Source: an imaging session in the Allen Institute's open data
# Fast motion quiets a column of visual cortex, and the cells that prefer it gather in a thin band

A bold pattern sweeping across the visual field might be expected to make visual cortex busier. In this mouse it did the reverse. The 3,645 neurons recorded in one column of primary visual cortex (V1) were, on average, about as active in front of a plain grey screen as during faint moving stripes, and less active during strong ones. The fastest stripes suppressed about four cells for every one they excited.

The motion was still represented through the depth of the column. It was clearest in a band of neurons 200 to 240 µm below the surface, which responded first and held most of the cells that preferred high speeds. Cells only 40 µm above that band seldom preferred high speeds. Slow stripes acted differently again: their deepest suppression came after they had gone.

## The circuit and the experiment

Visual signals from the thalamus enter V1 mainly in layer 4 and deep layer 3, and pass upward to the rest of layers 2/3. Excitatory neurons with similar preferences tend to excite one another, while inhibitory neurons pool local activity and restrain it. A stimulus therefore both drives cells and takes activity away from them. Seeing the balance requires a broad sample that includes the cells a stimulus fails to excite.

This five-month-old male mouse expressed the calcium indicator jGCaMP8s, concentrated in cell bodies, under a driver common to all neurons. Excitatory and inhibitory cells were both labelled and cannot be told apart. Eight planes, each 400 µm wide, were imaged between 43 and 322 µm deep, about 11 times a second for an hour. Activity is given as the percentage change in a cell's fluorescence (ΔF/F) from a slowly moving baseline.

The mouse was free to run on a disc and had no task. It saw drifting stripes (gratings) in eight directions, for 2 s each with 1 s of grey between them. Two contrast blocks varied contrast from 5% to 80% at a drift rate of 1 cycle per second (1 Hz). Two speed blocks varied the rate from 1 to 15 Hz, or 25 to 375 degrees per second, at 80% contrast. Of the 1,120 trials, 27 stayed grey, and six minutes of grey divided the session in half. The logged stimulus times ran one second late; the times here follow the screen's light sensor and agree with the neurons' responses.

The standard result held. Some grating reliably drove 43% of the cells, by a strict criterion that shuffled trials passed for about 0.2%, or 51% when the two kinds of block were judged separately. Driven cells were typically selective for orientation, and about two thirds of those driven in the speed blocks preferred 1 or 2 Hz.

## Strong gratings take activity away

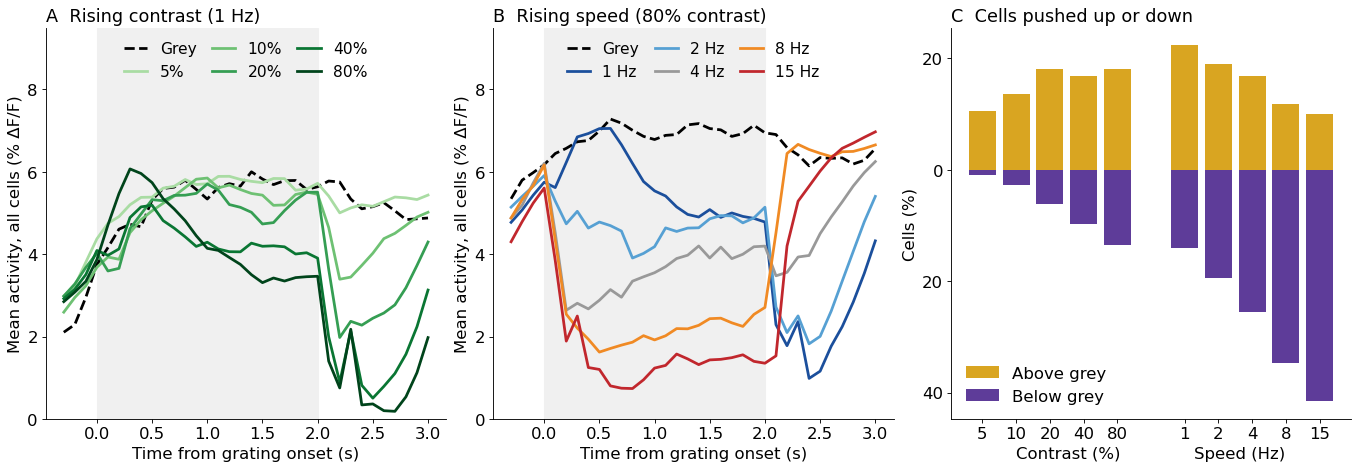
**Mean activity falls with contrast and, more steeply, with speed.** In the contrast blocks the population averaged 5.6% ΔF/F on grey trials, 5.7% at the lowest contrast and 4.3% at the highest (panel A; shading marks the grating). In the speed blocks it averaged 7.0% on grey trials, then 5.7%, 4.7%, 3.6%, 2.1% and 1.3% as the rate rose from 1 to 15 Hz (panel B). Fast gratings completed half of this fall in about 130 ms. Averaged over directions, the 15 Hz grating pushed 42% of cells significantly below their grey level and 10% above it (panel C).

Glow from surrounding tissue does not account for this. With all of that signal subtracted, 31% of cells were still suppressed at 15 Hz and 13% excited. Running does not account for it either, since the population sat at 1.4% when the mouse ran and 1.2% when it stood still.

The case is weaker for slow gratings. At 1 Hz the cells split evenly above and below their grey level (the excess of excited cells in panel C depends on the statistical test), and net suppression appeared mainly when the mouse was still. The six minutes of grey give a second reference. On a fixed baseline, which such a long period requires, the population averaged 5.4% there, close to its level at 1 Hz (5.0%). Every faster grating lay lower, from 4.0% at 2 Hz to 0.6% at 15 Hz.

**A large group of neurons is more active on an empty screen than during strong gratings.** Across all the high-contrast gratings, 30% of cells fell significantly below their grey level. Most of them, a quarter of the whole population, were not reliably driven by any grating, and even their best one typically left them at about their grey level. Of the suppressed cells identified in the first half of the session, 97% were below their grey level again in the second. They made up 13% of cells at 84 µm and 43% at 243 µm. They also included 28 of the 51 cells in the sparse top plane, which is presumably layer 1, where neurons are inhibitory.

Part of their activity on grey looks like a rebound. On the fixed baseline, they rose to 17% when the long grey period began, then settled over about a minute to 10%. That was still well above their level during 15 Hz gratings, which was −3%.

Other work shows that inhibitory neurons expressing the peptide VIP are suppressed by strong gratings, while those expressing somatostatin are recruited (Millman et al., 2020, eLife). Inhibitory neurons of all kinds make up a fifth of the cortex's neurons at most, so many of the suppressed cells here are probably excitatory. A plausible mechanism is that large, fast gratings keep driving inhibitory neurons at rates that most excitatory neurons cannot follow. A fall in ongoing thalamic input could have the same effect, and calcium signals cannot separate the two.

## A band at 200 to 240 µm is rich in fast cells

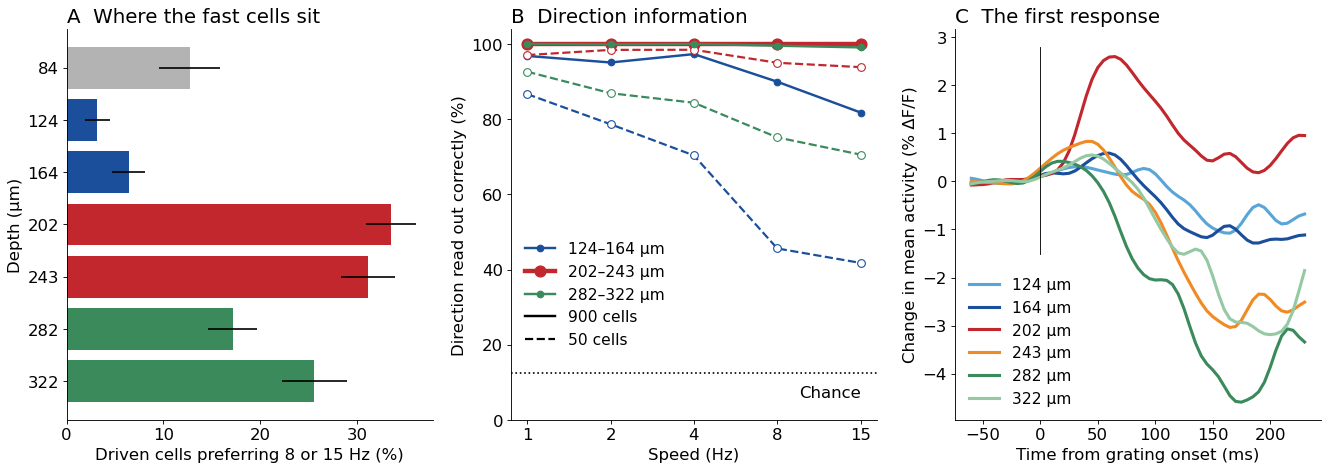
**Preference for speed changes abruptly with depth.** Of about 1,500 cells driven in the speed blocks, 317 responded best at 8 or 15 Hz. These fast cells made up 3% of driven cells at 124 µm and 6% at 164 µm. One plane deeper, at 202 µm, they made up 34%, and at 243 µm 31% (panel A; bars show standard errors). They were scattered across the width of those two planes, forming a sheet. The band is not their only home: the share was 13% at 84 µm, 17% at 282 µm and 26% at 322 µm. The 202 µm plane alone was barely quieted by 15 Hz gratings, averaging 5.2% ΔF/F against 6.2% on grey.

The step appeared in both halves of the session, with and without running, and with the surrounding glow removed. It was not a matter of weak signals in the upper planes. Among strongly responding cells alone, 48% were fast in the band and 5% in the two planes above it.

Cells outside the band still reported fast motion, but it took more of them (panel B). At 15 Hz, the direction shown on a single held-out trial could be read from 50 random cells in the band on 94% of trials, against a chance level of 12.5%. Fifty cells below the band gave 71% and fifty above it 42%, whereas at 1 Hz all three groups gave 87% or more. With 900 cells, the 15 Hz scores rose to 100% in the band, 99% below it and 82% above it. The stimulus that left the column quietest was thus still clearly encoded within it.

V1 is known to favour lower temporal frequencies than its thalamic input does (Camillo et al., 2020, Frontiers in Neuroscience). The step seen here suggests that some of that slowing happens inside the cortex, across a few tens of micrometres. Synapses that weaken under rapid use, or inhibition that outpaces excitation, could keep fast signals from driving most of the upper cells.

**The band also responds first.** After a high-contrast grating appeared, mean activity at 202 µm reached half of its first peak at about 40 ms and peaked at about 60 ms (panel C). These times are good to roughly 20 ms. Within the first 100 ms, 31% of cells at that depth had risen significantly, compared with 16% at 243 µm and 7–8% in the two planes above. Only 1–2% passed the same test just before the grating. The few early cells at other depths followed within about 20 ms, so the band stands out mainly in how many of its cells respond early. At 282 µm the main early event was a fall, which reached its trough at about 170 ms.

The order held among the fast cells themselves. Those in the band reached half of their full response in a median of 0.24 s. Those above it took 0.61 s and those below it 0.65 s, and the gap remained among cells with responses of similar size. Such delays are much too long for a single synapse. They suggest that fast cells outside the band build up activity against the early suppression.

Early responses and a taste for high rates are what direct thalamic input should produce, so the band is probably the upper part of the thalamic input zone. That is an inference from function, and 200 µm is shallow for layer 4. Cell bodies at 322 µm were noticeably larger in cross-section than those in the band (about 120 against 80–85 µm²). This hints that the deepest plane approached layer 5, and that the layers here lay closer to the surface than usual.

## Slow gratings leave a silence behind

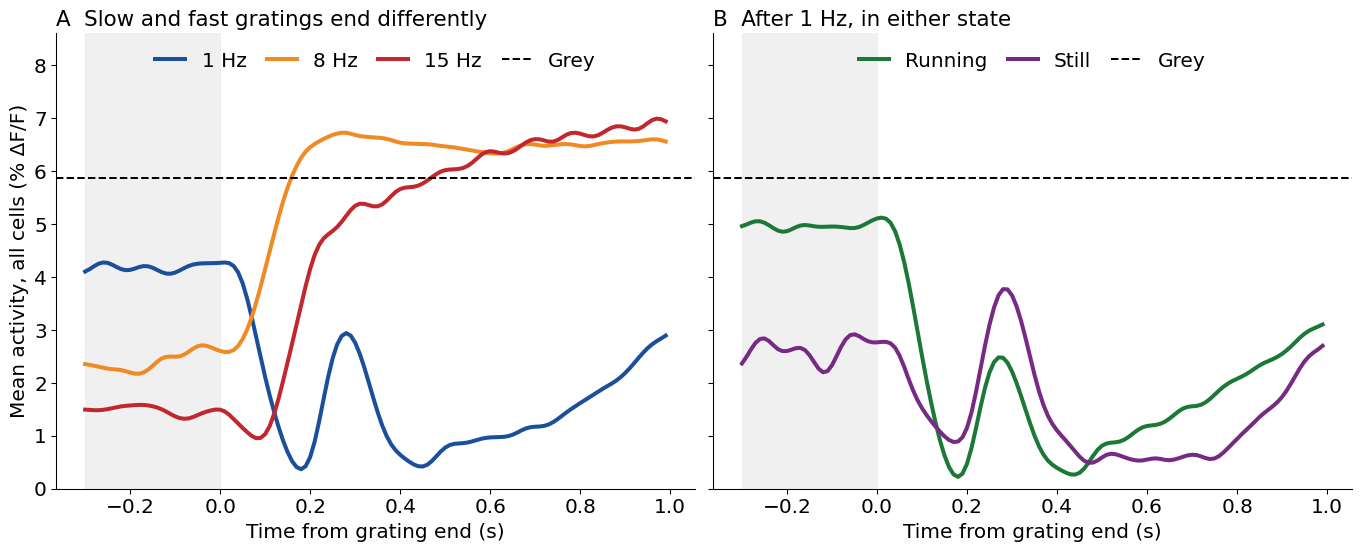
**The end of a grating has opposite effects at low and high speeds.** When an 8 or 15 Hz grating vanished, the population rose on 96% of trials. It was halfway back to its grey level after 120 ms and 200 ms respectively (panel A). When a strong 1 Hz grating vanished, the population fell from 4.2% to 1.3% ΔF/F. It fell on 90% of trials overall, and on 70% of those when the mouse was still. Firing inferred from the calcium signal dropped to 42% of its grey level. The changeover between the two behaviours lay near 4 Hz during running and near 2 Hz during stillness.

The silence deepened with contrast. Activity 0.4 to 0.9 s after the grating was 5.3% following the faintest one, 2.8% following 20% contrast and 0.5% following 80%. It also had a stereotyped shape: a trough at 180 ms, a brief burst at 280 ms and a second trough at about 450 ms. Recovery was still incomplete when the next grating arrived. The timing was nearly the same whether the mouse ran or stood still (panel B), which argues against body movement as the cause.

The cells were not simply tired from firing. Slow-preferring cells fell to 0.3%, against 3.0% on grey, even after gratings at right angles to their preference, which had barely driven them. Cells that the grating had suppressed stayed suppressed as well. The silence therefore seems to be imposed on the network as a whole.

The two troughs are 270 ms apart, about one cycle at 4 Hz. Visual stimuli are known to evoke oscillations of 3 to 5 Hz in awake mouse V1, and familiar stimuli do so strongly (Gao et al., 2021, Journal of Neuroscience). The burst may be one damped cycle of that rhythm, perhaps generated in the loop between thalamus and cortex. Why only slow gratings trigger it is unknown. One guess is that removing a slow grating is a large, abrupt change for cells following individual stripes, whereas removing a fast one mostly lifts a steady inhibition.

## What the cells carry from one trial to the next

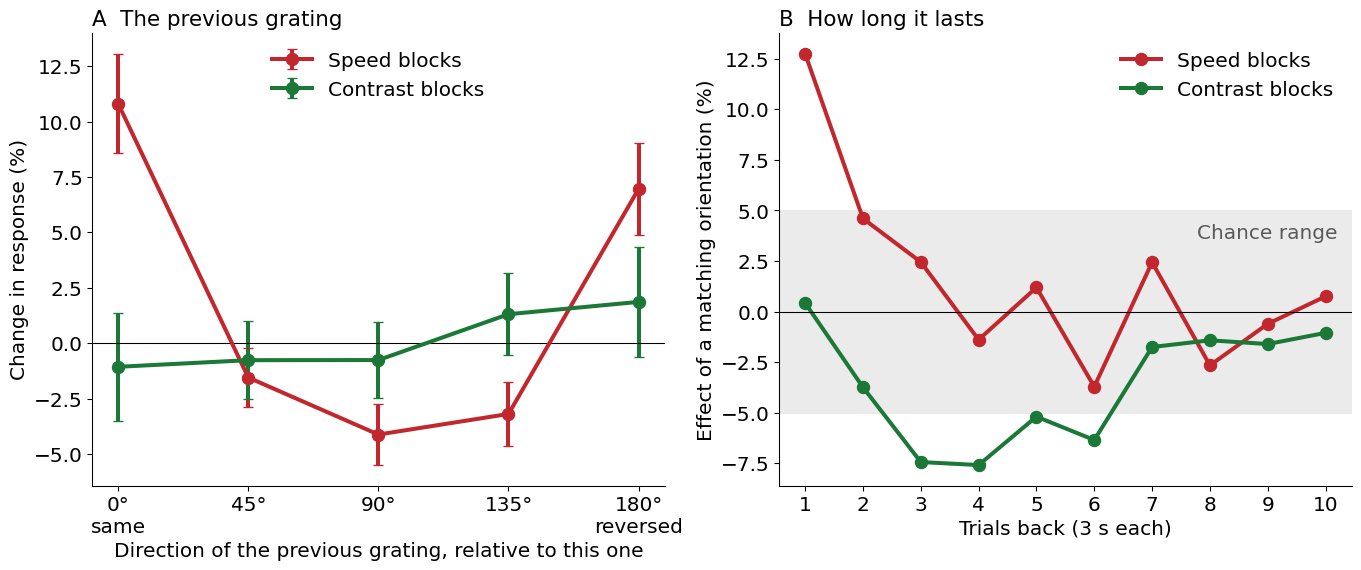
**In the speed blocks, repeating an orientation strengthens the response.** Adaptation would predict the opposite. Yet cells responded 13% more strongly to a grating they liked when the previous one had shared its orientation (standard error 2%; p < 0.001 against shuffled trial order, with running allowed for). The gain followed the stripes' orientation, since a grating moving in the reverse direction worked nearly as well as a true repeat (panel A). It appeared in both speed blocks, at 6% and 18%, in fast and slow cells, and above, within and below the band. It was 14% while the mouse ran, but weak or absent when it stood still (3%, standard error 3%). Two trials later it had shrunk to within the range of chance (panel B).

Leftover calcium from the previous response explains at most part of this. The gain was 12% in inferred firing, and 10% late in the new grating. It was still 8% after subtracting each cell's level just before onset.

The contrast blocks showed no such gain (0%), even after their strongest gratings. Instead, a matching orientation three to six trials earlier, or 9 to 18 s before, reduced responses by 5–8%. This unanticipated effect was small but appeared in both contrast blocks. In those blocks an 80% grating also cut the early response to the next one by about 15%, pooled over orientations, as though the silence were spilling into the following trial.

In other work, a flashed grating left a late depolarisation in mouse V1, lasting about 2 s, that enhanced responses to the same orientation (Funayama et al., 2015, PLoS Biology). A similar trace among like-tuned cells could underlie the gain seen here. One possibility is that brief facilitation and slower adaptation coexist, and that a steady stream of high-contrast gratings saturates the adaptation and exposes the facilitation. This session cannot test that.

## Preferences hold while the state changes

**Cells keep their tuning, and running mostly scales it.** Of 546 cells that responded clearly in the first half, 79% preferred the same one of eight directions about half an hour later, and 88% the same orientation. Comparing alternate trials, which removes the passage of time, gave 86% and 93%. Most apparent changes were therefore trial-to-trial noise, with a modest real shift. Speed class was especially firm: 95% of the cells that were fast in the first half were fast in the second.

Some of the shift came from behaviour. The mouse ran on 46% of trials in the first half and 70% in the second, and running raised driven cells' best responses 1.45-fold. With running matched, a typical driven cell's tuning correlated at 0.77 across halves, against 0.81 for random splits of the same trials. The focal planes moved by less than 1 µm. This pattern fits preferences set by stable wiring, with a gain set by the animal's state.

**Faint and fast gratings recruit cells with different directional biases.** Of the 1,309 cells driven in the contrast blocks, 19% responded best at only 5% or 10% contrast. A third of those (34%) preferred one direction, compared with 10% of the cells that peaked at 80% contrast. By the convention of earlier experiments that direction is front-to-back, the way the world moves past a running mouse. This bias has been described before and attributed to VIP neurons releasing excitatory cells from inhibition (Millman et al., 2020).

The fast cells leaned another way. Their three most favoured directions ran from back-to-front round to one of the verticals and accounted for 59% of them (50% on running trials alone), where an even spread would give 38%. Both biases were present in each half of the session. The origin of the second is unknown; it could be inherited from direction-selective input.

## What this column suggests

In this column, strong stimuli redistributed activity and often reduced its total. Grey supported widespread ongoing activity. Slow gratings exchanged some of it for the firing of tuned cells and left a pause behind. Fast gratings removed much of it and drove a minority of cells, most of them in one band, yet their direction could still be read above and below that band.

These are observations from one site in one mouse on one day. Pupil size and eye movements were not available, so arousal is controlled only as far as running reflects it, and the screen's true contrast at 15 Hz is unknown. The inhibitory mechanisms and the layer assignments remain hypotheses. Molecular identification of the same cells would show whether the fast band and the suppressed quarter of the population are distinct cell types, or ordinary neurons with different inputs.

